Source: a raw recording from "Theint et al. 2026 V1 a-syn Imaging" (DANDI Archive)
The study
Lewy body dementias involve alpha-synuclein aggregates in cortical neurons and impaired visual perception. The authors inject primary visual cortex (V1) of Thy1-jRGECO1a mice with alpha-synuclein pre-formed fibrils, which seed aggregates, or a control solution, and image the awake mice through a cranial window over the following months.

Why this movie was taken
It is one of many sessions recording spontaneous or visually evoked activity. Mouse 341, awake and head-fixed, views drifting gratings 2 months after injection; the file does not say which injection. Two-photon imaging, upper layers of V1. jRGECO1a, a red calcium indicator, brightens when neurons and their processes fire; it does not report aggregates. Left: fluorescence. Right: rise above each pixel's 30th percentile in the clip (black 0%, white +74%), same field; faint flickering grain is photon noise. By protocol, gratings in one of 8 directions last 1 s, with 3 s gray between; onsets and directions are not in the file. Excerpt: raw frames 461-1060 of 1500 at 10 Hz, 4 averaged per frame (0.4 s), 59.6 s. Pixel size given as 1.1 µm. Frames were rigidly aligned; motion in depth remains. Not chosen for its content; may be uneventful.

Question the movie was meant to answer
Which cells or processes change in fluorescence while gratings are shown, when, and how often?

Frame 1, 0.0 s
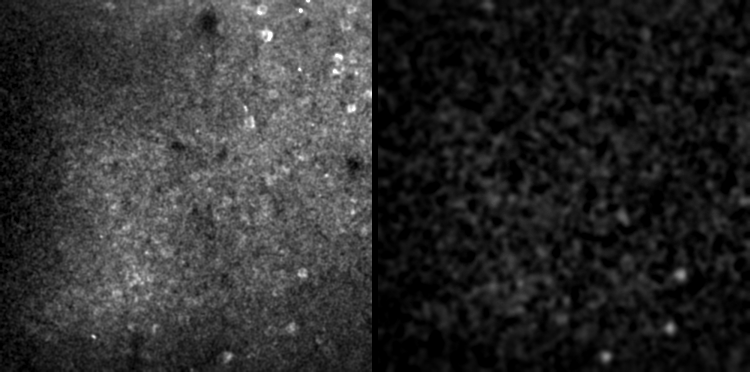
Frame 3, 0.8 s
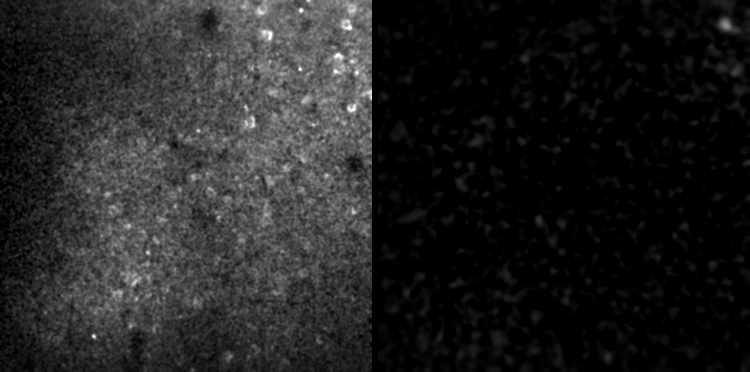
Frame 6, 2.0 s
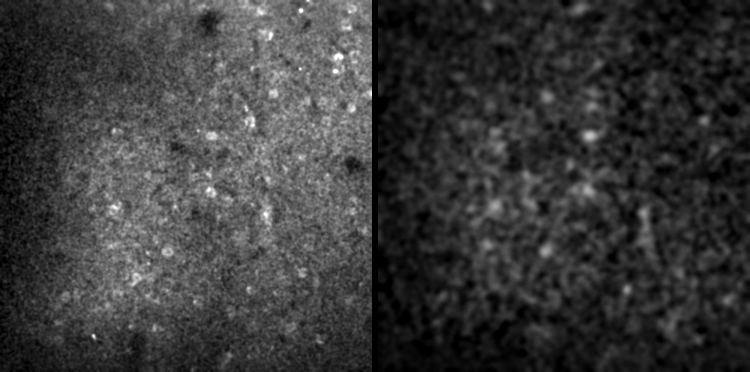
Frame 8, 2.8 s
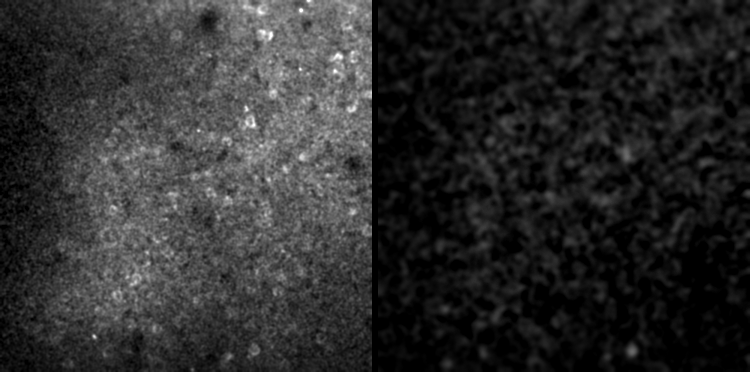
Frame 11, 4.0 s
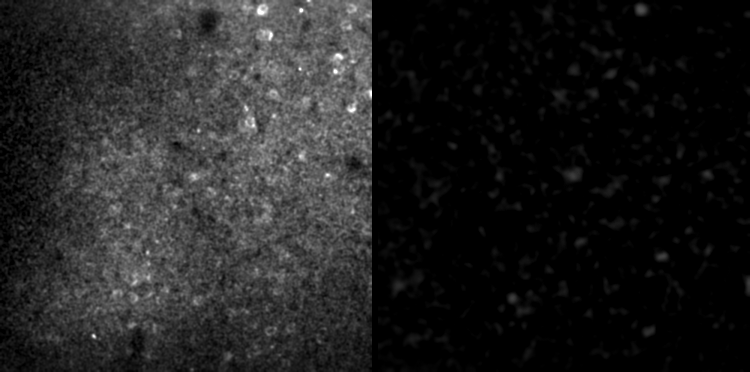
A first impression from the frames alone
Activity passes from one frequently active neuron to another over tens of seconds. In the sheets the first soma is raised above its own baseline at 0.0, 8.4, 11.6, 13.2, 13.6, 16.8, 17.6, 18.8 and 25.2 s. I cannot find it raised in any sheet after that, even during the strong 34.0 s response. The second soma is not raised early. It appears at 17.6 s and recurs at 18.4, 18.8, 32.0, 34.0, 35.6, 40.8, 44.0, 47.6, 54.4 and 54.8 s, many of them off the 4 s beat. The notes treat these as separate bursts and do not describe a slow change in which neuron is active. Possible causes are a shift in arousal, slow changes in excitability, or adaptation. A slow drift in depth that favours one cell and then the other is the main rival. The sheets sample only some frames, so the silence is provisional.

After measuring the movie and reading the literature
Neurons shift activity slowly, but no handover
In one minute of imaging, one visual-cortex neuron was mostly active early and another mostly late, more than scattered bursts would give, but they also fired together and many neighbours changed too, so this looks like ordinary slow variation between neurons rather than activity passing from one to the other.

Tests that could not be run come first: full 1500-frame traces, running and pupil, grating times, and the same cells in another session. The cause is therefore untested. The strictest tests here also came out weak: with 8-s blocks 5 of 95 cells pass, the number expected by chance.

Neurons in upper visual cortex fire in short bursts, and each may be busier in one half of a minute. The first reader proposed that activity passed slowly from one soma (A) to another (B). Traces confirm an early-biased A and a late-biased B, but not A's silence: A is raised at 32.0 s and has its largest event at 34.4 s, after which it stays below threshold. The cells also fire together at 17.6, 32.0 and 34.4 s, so a handover in the strict sense is contradicted.

Is the bias more than scattered bursts? At short scale, yes. Shuffling 2-s blocks within each cell, 18 of 95 active cells are biased at p < 0.05 where about 5 are expected, 17 of 93 without A and B, and the spread of biases exceeds chance. Biases go both ways and have no spatial gradient. B survives correction marginally (0.05), A does not (0.19). With 4-s blocks 11 of 95 cells pass and neither does after correction. Excess spread appears in 3 of 5 other movies at 2 s, 2 of 5 at 4 s and 1 of 5 at 8 s, including darkness. Some of this is clustering of bursts over seconds. Event-count tests found no excess.

My first reading, chance alone, relied on rotating whole traces, a test that cannot detect slow change. I withdraw it.

Could the recording produce this? Four-frame averaging cannot make a half-minute bias. The excerpt fixes where early ends and late begins, and sampled sheets caused the missed event at 34.4 s. A small depth change remains possible: floors of A and B move oppositely (-5.7%, +10.2%), and floor change tracks bias across cells (r 0.71), as residual calcium would also give. The image outside active cells shifts slightly after 30 s. Against it, rings are stable and A is bright late.

Population activity repeats every 32 s in 4 of 4 grating clips and 0 of 2 dark clips, implying a fixed order of directions (inference); this may time some of B's events.

Opposite slow rate changes among individual cortical neurons, largely tied to arousal, are known (PMC6458908). Nothing here is new beyond one short example. The source text was unreadable, and the mouse's injection is unknown, so no disease link is claimed.

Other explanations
(1) Burst clustering over a few seconds plus selection, with no slower change, about 20%. For: the excess shrinks with block length and few cells survive correction; no event-count excess. Among 11 cells with at least 8 unmerged events, 1 of 55 pairs is as unequal as A and B (the pair itself meets this limit). Against: 2-s and 4-s excess in population spread (sd p < 0.001 and 0.004); B stays low at 8-s blocks (p 0.012).

(2) Slight drift in depth favouring B over A, about 12%. For: floors move oppositely (-5.7%, +10.2%), and floor change follows early/late bias across cells (r 0.71); the image outside active cells correlates 0.968-0.972 among the first three 10-s epochs but 0.955-0.970 between first and last three. Residual calcium would also raise the floor, so this does not separate them. Against: static-structure gain is steady at 0.995-1.008 (SE 0.008), rings are stable, and A reaches 0.86 at 34.4 s while B is bright.

(3) Activity passing from A to B, as stated, about 3%. Against: joint firing at 17.6, 32.0 and 34.4 s, r +0.13, and many other cells changing in both directions.

(4) Stimulus order contributing to B's timing (compatible with the above, not exclusive), about 35%. Population activity repeats at 32 s in 4 of 4 grating clips and 0 of 2 black-screen clips, so directions probably cycle in a fixed order (inference). B rises near 2.4, 18.4, 34.4 and 50.0 s (16-s period p 0.045, one of six tested, not significant after correction). Against: late bias persists without those trials.

(5) Bleaching: excluded by steady field brightness.

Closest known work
Nearest: PMC6458908 (opened, passages). Individual neurons in awake mouse cortex change rate over tens of seconds; many are anticorrelated with the population on slow but not fast timescales, largely with arousal, and it cites earlier V1 reports of cells coupled positively and negatively to arousal. Same: neighbouring cells with opposite slow changes. Differs: electrophysiology, mainly medial prefrontal cortex, long recordings, pupil measured. What is left as new: nothing beyond one 60-s example with a red calcium indicator in V1.

PMC9481246 (opened, passages): within-session shifts in mouse visual unit activity linked to running and pupil, including gratings; over longer blocks.

PMC4534383 (opened, passages): shared gain and offset variability in V1; population-wide rather than opposite in two cells.

PMC6181368 (opened, passages): Thy1-jRGECO1a V1 grating responses in anesthetized mice, half-decay 110-180 ms; slow change not analysed in passages read.

PMC8643497 (opened, passages): raised activity in S1 after striatal fibrils; group-level.

PMC8397766 (opening of abstract only): grating responses stable across weeks.

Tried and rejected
My first draft said chance alone accounts for the pair. That rested on whole-trace rotation, which keeps slow changes and is the wrong test for them. Block shuffling with a measured false-positive rate of about 5% replaced it and came out partly against that draft. A burst-placement shuffle agreed for A (p 0.002) and B (p 0.006), false-positive rate 4.5% when checked in a check. One run failed midway and was repeated. Bleaching and lateral drift were rejected; small depth drift could not be. Following A and B into same-mouse clips failed for lack of registration. A 1500-frame test and alignment to running or pupil could not be run: only raw frames 461-1060 and no behaviour were available.

